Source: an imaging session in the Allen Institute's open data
# Success without control: faint signals from motor cortex in a brain-computer interface

For an hour, the brightness of one cell in a mouse's motor cortex pulled a water spout towards its mouth. The spout arrived on 278 of 295 trials, and it kept arriving while the task was made eight times harder. That looks like a neuron being trained. Yet the cell showed almost no detectable bursts, and it would have done just as well had the trials begun at random moments. Its resting brightness, which drifted and once jumped with the focus, and the random flicker of its light did nearly all the work.

The tissue did carry signals related to behaviour, chiefly in cells that controlled nothing. One responded when the spout withdrew and, after the first ten minutes, during licking. Another gave rare, brief events around licking. Half the cells seemed to be suppressed after drinking, but mostly because the microscope's tracking jumped as the brain moved.

## The circuit and the task

Layer 2/3 of motor cortex combines sensory input with signals about the animal's own movements, and its activity changes as skills are learned. A brain-computer interface tests that flexibility by making reward depend on one chosen "conditioned" cell. In a study of this task, mice raised the conditioned neuron's activity 2.2-fold within 40 trials, while most neighbours changed little. The neuron moved the spout in brief bursts, mainly during the last second before reward (Daie and colleagues, 2026, preprint).

Here, 24 hand-picked cells were imaged 58 times a second, 120 µm deep in primary motor cortex, near the top of layer 2/3. Each cell's brightness was read within an outline, which also collects light from surrounding fibres. The microscope moved these outlines in steps of 2 to 4 µm to follow the brain.

Three minutes of rest preceded 61 minutes of the task. The mouse was a female of almost six months. She carried the gene-editing enzyme Cas9, but her genotype includes no activity sensor, and the records name no injection or targeted gene. The sensor, the cell types and her previous training are therefore unknown. I assume a calcium sensor, so that brighter means more active.

After a success, the next trial waited until the conditioned cell's signal had stayed low for 0.2 s, which typically took 2 s but once took 43 s. The spout then withdrew 7 mm, and a sound cue followed about 0.75 s later. Whenever the cell was brighter than a fixed threshold, the spout advanced, faster for a greater excess. It had 10 s to arrive, and a lick then released water. The threshold never changed, but the amount of signal needed to complete the trip was adjusted 13 times. Applying this rule to the cell's recorded brightness gives the true outcome on 294 of 295 trials.

## What this session shows

### 1. Few cells had clear activity of their own

Only three of the 24 cells stood out clearly from the fluctuations they shared with their neighbours. One rose and fell over seconds, and two produced brief events, although in one of these the cause was probably movement. Four more showed a weak excess of upward over downward events. The other 17 showed none, and they included the conditioned cell, which had only a handful of large deflections, up or down, in the whole hour.

Signals were small. Even the clear events were only about 20% above resting brightness, while single frames flickered by 12 to 19%. In the conditioned cell, frame-to-frame flicker made up 92% of the variance around its slowly changing baseline. It behaved like the noise of counting photons: across the cells, its variance grew roughly in proportion to brightness.

The cells also fluctuated together, with a median correlation of 0.23 between pairs. The pattern of those correlations was nearly the same at rest and in the task (r = 0.84). This need not reflect wiring, because measured motion accounted for about a fifth of a typical cell's smoothed fluctuations, and for half or more in the worst case.

Sparse firing is normal in upper cortex, but an almost flat trace in a cell chosen to drive the task is surprising. My guess is that the sensor reported spikes poorly against a large steady background. These cells may well have fired without being seen to.

### 2. The conditioned cell won rewards without help from trial timing

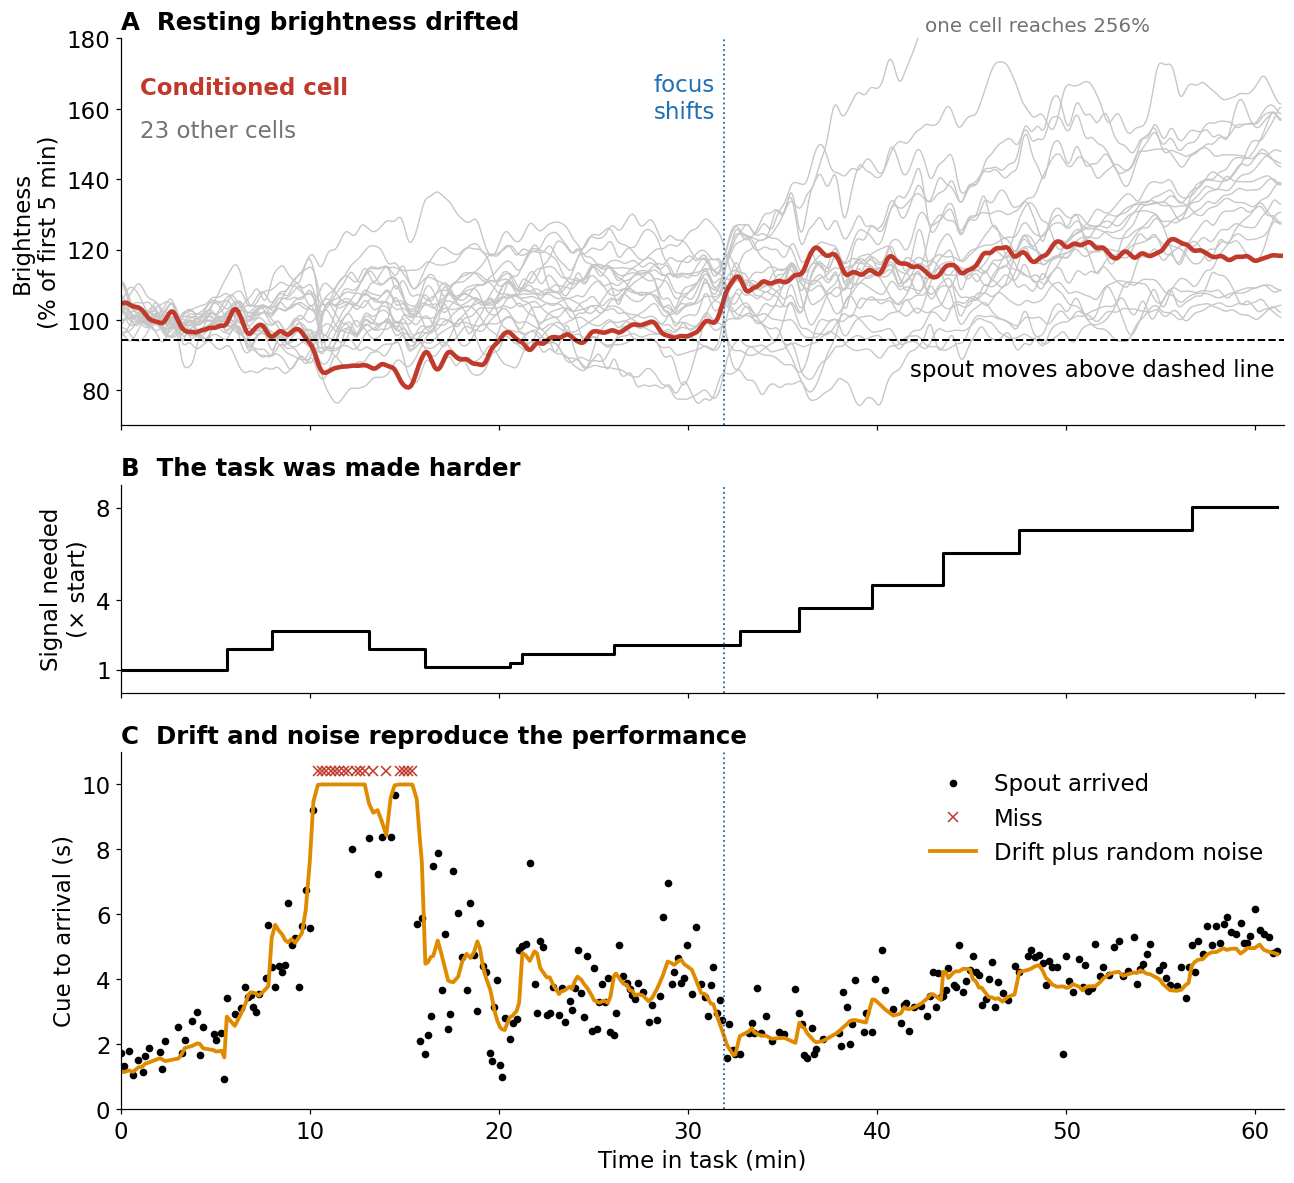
The threshold lay close to the conditioned cell's resting brightness. During the rest period, 43% of frames already exceeded it. At the starting difficulty, every tested 10 s stretch of that rest period would have delivered the spout, in a median of 2.6 s. The first real trials were somewhat quicker, at 1.8 s, because the cell was 9% brighter by then. Other cells changed by −20 to +18% across the same break, so this is weak evidence of effort.

A cell under the animal's control should do better after the cue than at other times. This one did not. With the cues displaced at random by 5 to 30 s, its brightness would have yielded 279 successes (95% range 276 to 283). The mean trial would have lasted 4.08 s, against 4.10 s for the same calculation with the true cues. The result is the same if the displaced trials must wait for a dim moment, as real ones did.

Indeed, no fast activity is needed to explain the performance. An artificial cell with the same minute-by-minute baseline and purely random flicker succeeds on 276 trials. Its trial durations follow the real ones with a correlation of 0.88, and it fails during the same stretch of the session (panel C). A change in firing sustained over minutes would, however, look the same as a drifting baseline.

The mechanism is simple. Upward flickers advance the spout, and downward flickers never push it back. Noise around a threshold therefore adds up to steady forward motion. With its flicker smoothed away, the cell would have won only 79 of the first 162 trials, instead of the 145 it did win. A mouse that receives water this reliably has little reason to change the cell's firing.

### 3. Failure and recovery followed the cell's resting brightness

All 17 misses fell between minutes 10 and 16, after the task had been made 2.7 times harder. They began as the image abruptly shifted sideways and the conditioned cell, already fading, dimmed by a further 8%. Other cells changed at that moment by −21 to +19%. The shift is not the whole explanation: the image was back in place within a minute, yet the cell stayed dim and 13 more misses followed. Through this stretch it sat about 15% below its starting brightness, and below threshold. At its starting brightness, or at the starting difficulty, it would have won all 17 trials. Steady success returned as the task was made easier.

At 32 minutes the cell's fortunes rose. The focal plane, which had wandered about 11 µm, returned to its original depth, probably because the experimenter refocused. The conditioned cell brightened by 12%. With no change in difficulty, the median trip fell from 3.5 s over the preceding ten trials to 1.8 s over the next four. Cells that had dimmed at minute 10 tended to brighten now, and the reverse (r = −0.70). That would suit cells lying slightly above or below a moving focal plane, although no change in depth was measured at minute 10.

Then the field as a whole grew brighter. Between the first and last five minutes all 24 cells gained, by a median of 34%, and one gained 156%. The conditioned cell gained 18%, less than 18 of its 23 neighbours. That was enough to hold it above threshold in 92% of frames. Without this gain it would have won fewer than 20 of the last 63 trials; it won them all. Even so, it did not keep pace with the rising demand, and the final trips took 5.3 s.

The cause of the late brightening is unresolved. The image came to match its initial reference less and less well, which suggests further displacement or a change in the tissue. A slow rise in resting calcium is also possible. Either way, the conditioned cell was not singled out, as it is when mice learn this task.

### 4. A small rise before arrival appeared in the second half

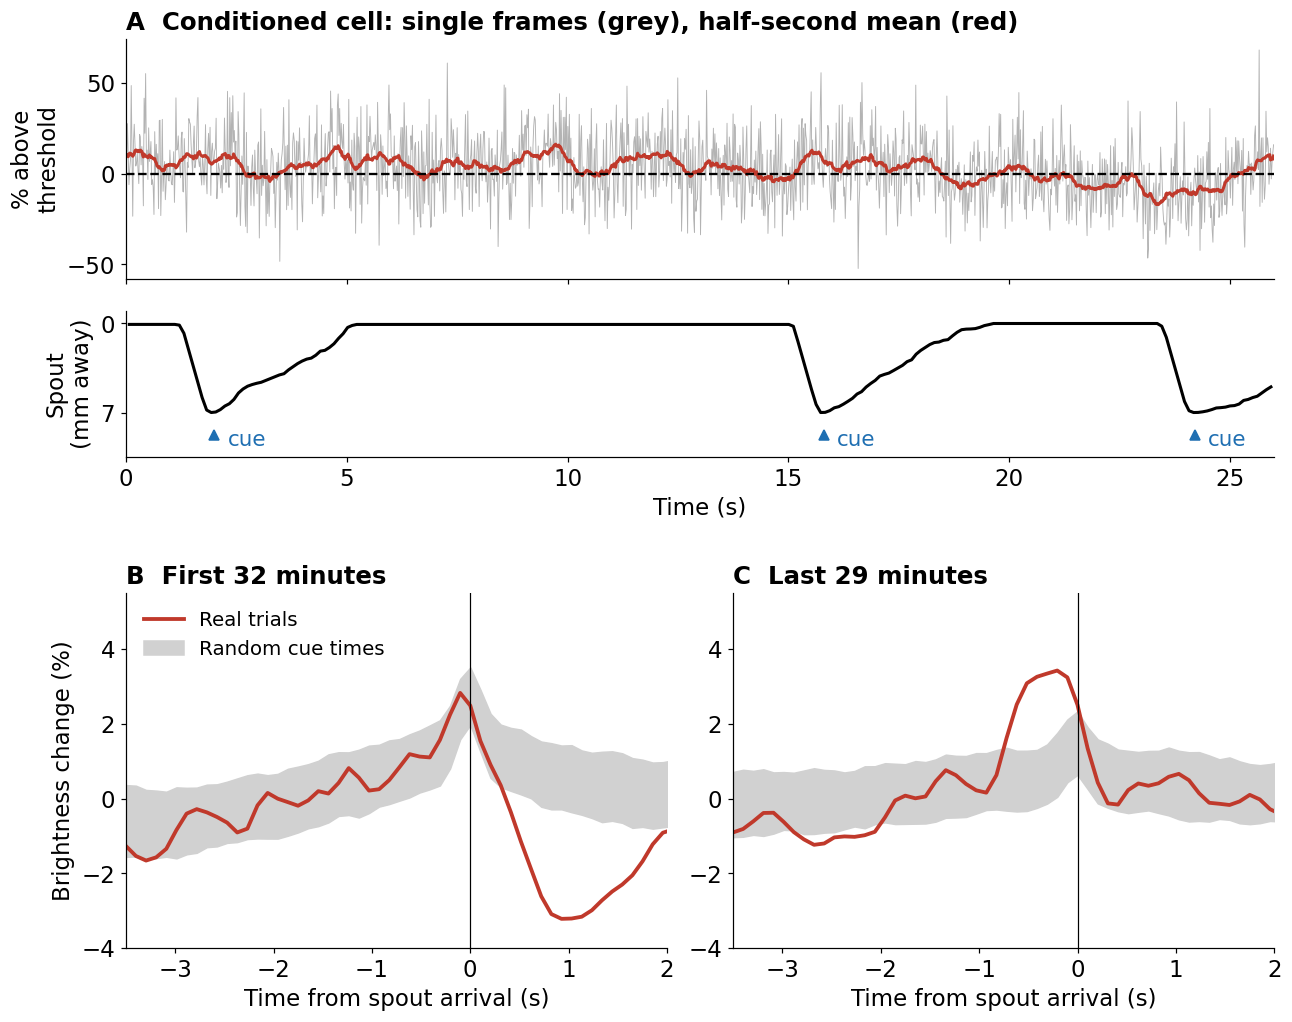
The conditioned cell flickered across its threshold during and between trials, and the spout crept in (panel A). On average, the cell did brighten just before the spout arrived. Some of that is guaranteed, since a trip tends to end during an upward fluctuation. In the first 32 minutes, the rise over the final second was 1.5%, and randomly timed trials produce 1.4% (panel B). The dip that follows arrival coincides with drinking.

In the last 29 minutes, however, the rise was 2.5%, against a chance value of 0.8% (95% range 0.2 to 1.4%; panel C). It was the second largest among the 24 cells, and about two thirds of it remained after allowing for motion and shared fluctuations. This is the best evidence here for learning, and it falls in the same final second in which trained neurons burst.

There are reasons for doubt. The rise ended abruptly, without the lingering tail expected of calcium. Two other cells dimmed by 1.6 and 2.0% at the same moment. The tongue first touched the spout about 0.15 s before arrival, so the mouse was probably already moving her jaw. The rise also exceeded chance only after the focus had changed, and it shrank from 3.0% to 1.9% while the task grew harder.

It could be a weak neural response to the approaching spout, or a small movement of the brain as the mouse prepared to lick. In either case it was worth only about 0.1 s per trial, and these trials were no quicker overall than randomly timed ones.

### 5. One slow cell responded to the spout's withdrawal, and came to respond to licking

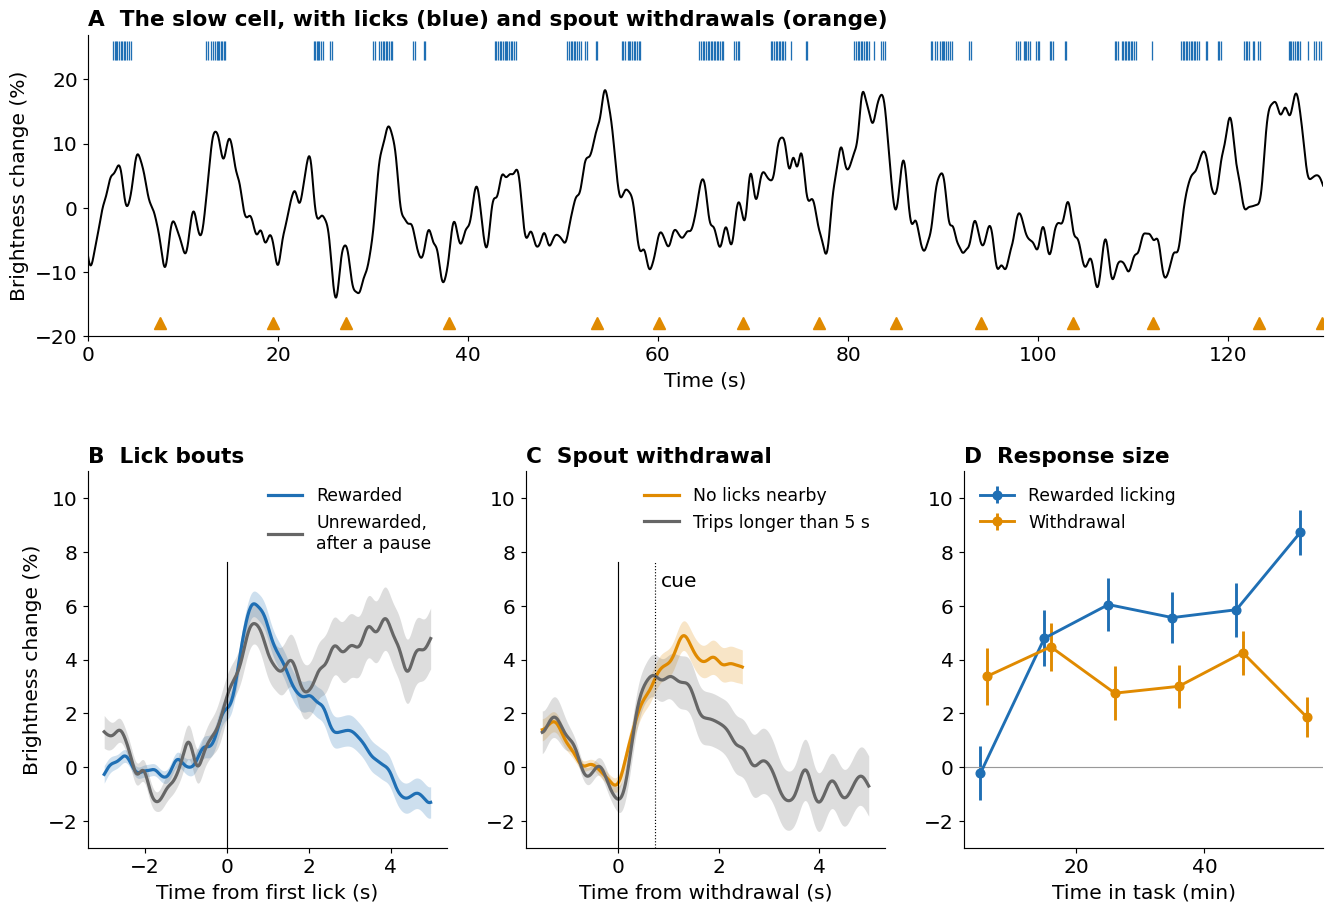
The clearest signal belonged to a cell with no influence on reward. Its brightness rose and fell over seconds, largely independently of the others (median correlation 0.06). Brain motion explained only about 5% of its variance.

This slow cell brightened by 5.3 ± 0.4% during rewarded bouts of licking (mean and standard error, 266 bouts), while the typical cell hardly changed. It began to rise before the tongue touched the spout, peaked 0.7 s after the first contact, and had fallen halfway by 1.6 s. A response of 4.2% remained after allowing for motion and shared fluctuations. Water was not required. In 69 unrewarded bouts that followed a pause of at least 3 s, the cell rose by 4.6 ± 0.7%, although from a dimmer starting level (panel B).

Nor did the cell require licks at the spout. When the spout withdrew with no licks near in time, it brightened by 3.7 ± 0.5%, and it was already rising before the cue sounded (panel C). It did not track the spout's slow return. On long trips it was back at its earlier level within about 3 s, while the spout was still advancing.

The two responses had different histories (panel D). The withdrawal response was there from the start. The response to rewarded licking was absent in the first ten minutes (−0.2 ± 1.0%), and then lay between 4.8 and 8.7% in every later ten-minute period. More licking does not explain the change: bouts with matched numbers of licks gave no response early and about 6% later. Short early trials may explain part of it, because the preceding withdrawal response had not yet faded. Among longer trials alone, though, the response still grew from 2.8 to 7.1%. Its emergence preceded the refocusing by about twenty minutes and survived it.

A cell that responds both to a retreating object and to licking may be following facial movement or arousal. Its smooth, sustained signal would suit a continuously firing neuron, perhaps an inhibitory one. Both ideas are guesses, since neither the face nor the cell's identity could be examined.

### 6. Two cells gave brief events around licking, but one was probably reporting movement

Two cells produced isolated events about half a second wide. One had about two dozen and no comparable downward deflections. The other had 72, against a single downward one. The events rose and fell almost equally fast, with only a faint version of the tail that calcium leaves after a burst of spikes.

Both cells favoured licking. In the first, about two thirds of events fell during or just around a lick bout, against roughly 40% expected by chance. In the second, the figures were 64% and 25%. Neither was dependable, given that the mouse drank 268 times.

The first cell produced most of its events in the first half of the hour, and measured motion predicted almost none of their height. Occasional bursts driven by input related to mouth movements would explain them.

The second went from 0.5 events a minute before the focus shift to 1.9 afterwards, which looks like recruitment. But a single 4 µm jump of its outline changed its brightness by about 15%. Three quarters of its events came within a second of such a jump, at five times the rate seen otherwise. The jumps themselves rose from 14 to 31 a minute over the same period. Its outline probably caught something brighter nearby as the brain moved, so many of its events may not be spikes at all.

### 7. Licking became compact, and the apparent suppression after it was mostly an artefact

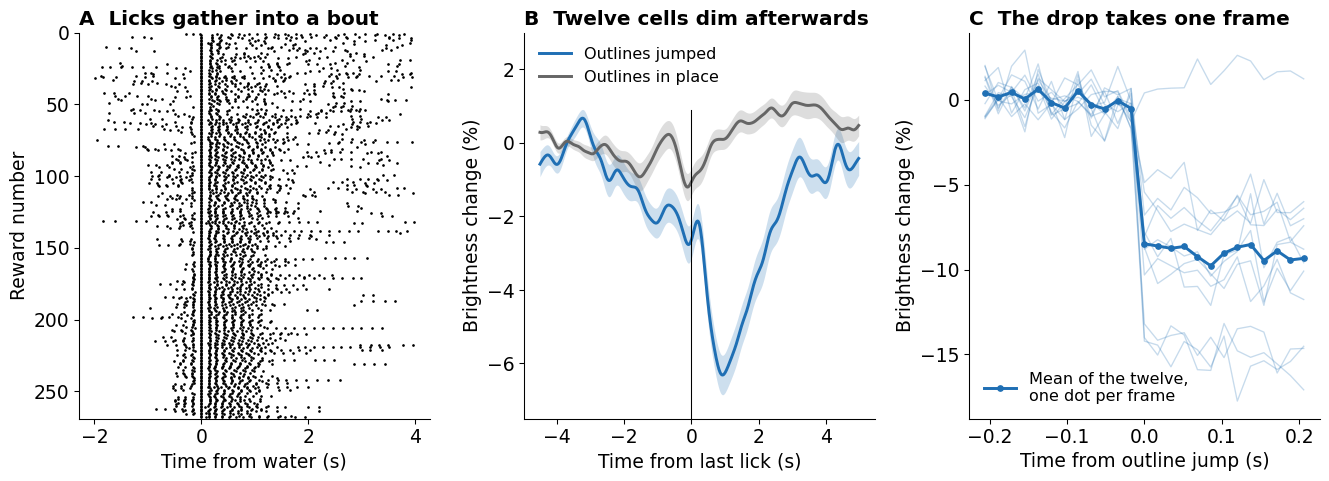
The mouse's behaviour changed even though her control of the cell hardly did. Over the first 60 rewards, her licks were scattered: 3.9 in the first second after water and still 1.9 in the third. Over the last 60, those counts were 6.3 and 0.3 (panel A). She left the spout waiting more than half a second on 20 of the first 60 rewards, and on none of the last 60. Across the session she was already licking before 79% of arrivals. She evidently tracked the spout, which required no control over it. Practice may have tightened the bout, though waning thirst could also have removed stray licks: she left four of the last five rewards uncollected.

After drinking, 12 of the 24 cells dimmed by an average of 1.0 to 4.6%, reaching a minimum 0.9 s after the last lick. This resembles a wave of inhibition at the end of a movement. But each cell's sensitivity to motion, measured away from drinking, predicted 84% of the dimming in these twelve. It also predicted which cells dimmed most (r = 0.67 across all 24).

The dimming depended on the outlines jumping 4 µm sideways. In 127 bouts after which they had jumped in the usual direction, the twelve cells dimmed by 5.8%. In 114 bouts after which they were in place, the cells did not dim at all (+0.3 ± 0.3%; panel B). Each such jump cut their brightness by about 9% within a single frame, far faster than calcium falls (panel C). Jumps followed 35% of bouts before the refocusing and 60% afterwards, and the dimming grew from about 1% to nearly 4%. Most likely, the jaw and tongue displace the brain slightly, and the coarse tracking overshoots and leaves the outlines partly off their cells.

The jumps do not explain everything. Even without them, a few cells dipped by about 2% somewhat earlier, around the last lick. They may be truly suppressed, or displaced by movements too small to track. Blood is another candidate: changes in blood vessels produce behaviour-locked signals of around 1% even in neurons carrying a fluorescent protein that does not sense activity (Yogesh and colleagues, 2025).

## What it adds up to

Other work shows that motor cortex can learn to drive a single chosen neuron. This session, in one mouse, shows a case in which the reward hardly depended on such learning. The conditioned cell's largest trial-related gain was a few percent, whereas drift moved its baseline by 15 to 18% and noise moved every frame by about as much. My interpretation is that the spout gave the circuit almost no information about which of its own activity had helped.

Nothing here shows that this cortex was unable to learn, or that Cas9 or any gene edit affected it. The positions of the cells were not available, so whether similar cells lay close together is unknown. What can be seen of the circuit is a sparse set of signals tied to the spout's withdrawal and to licking, carried most clearly by cells on which no reward depended.

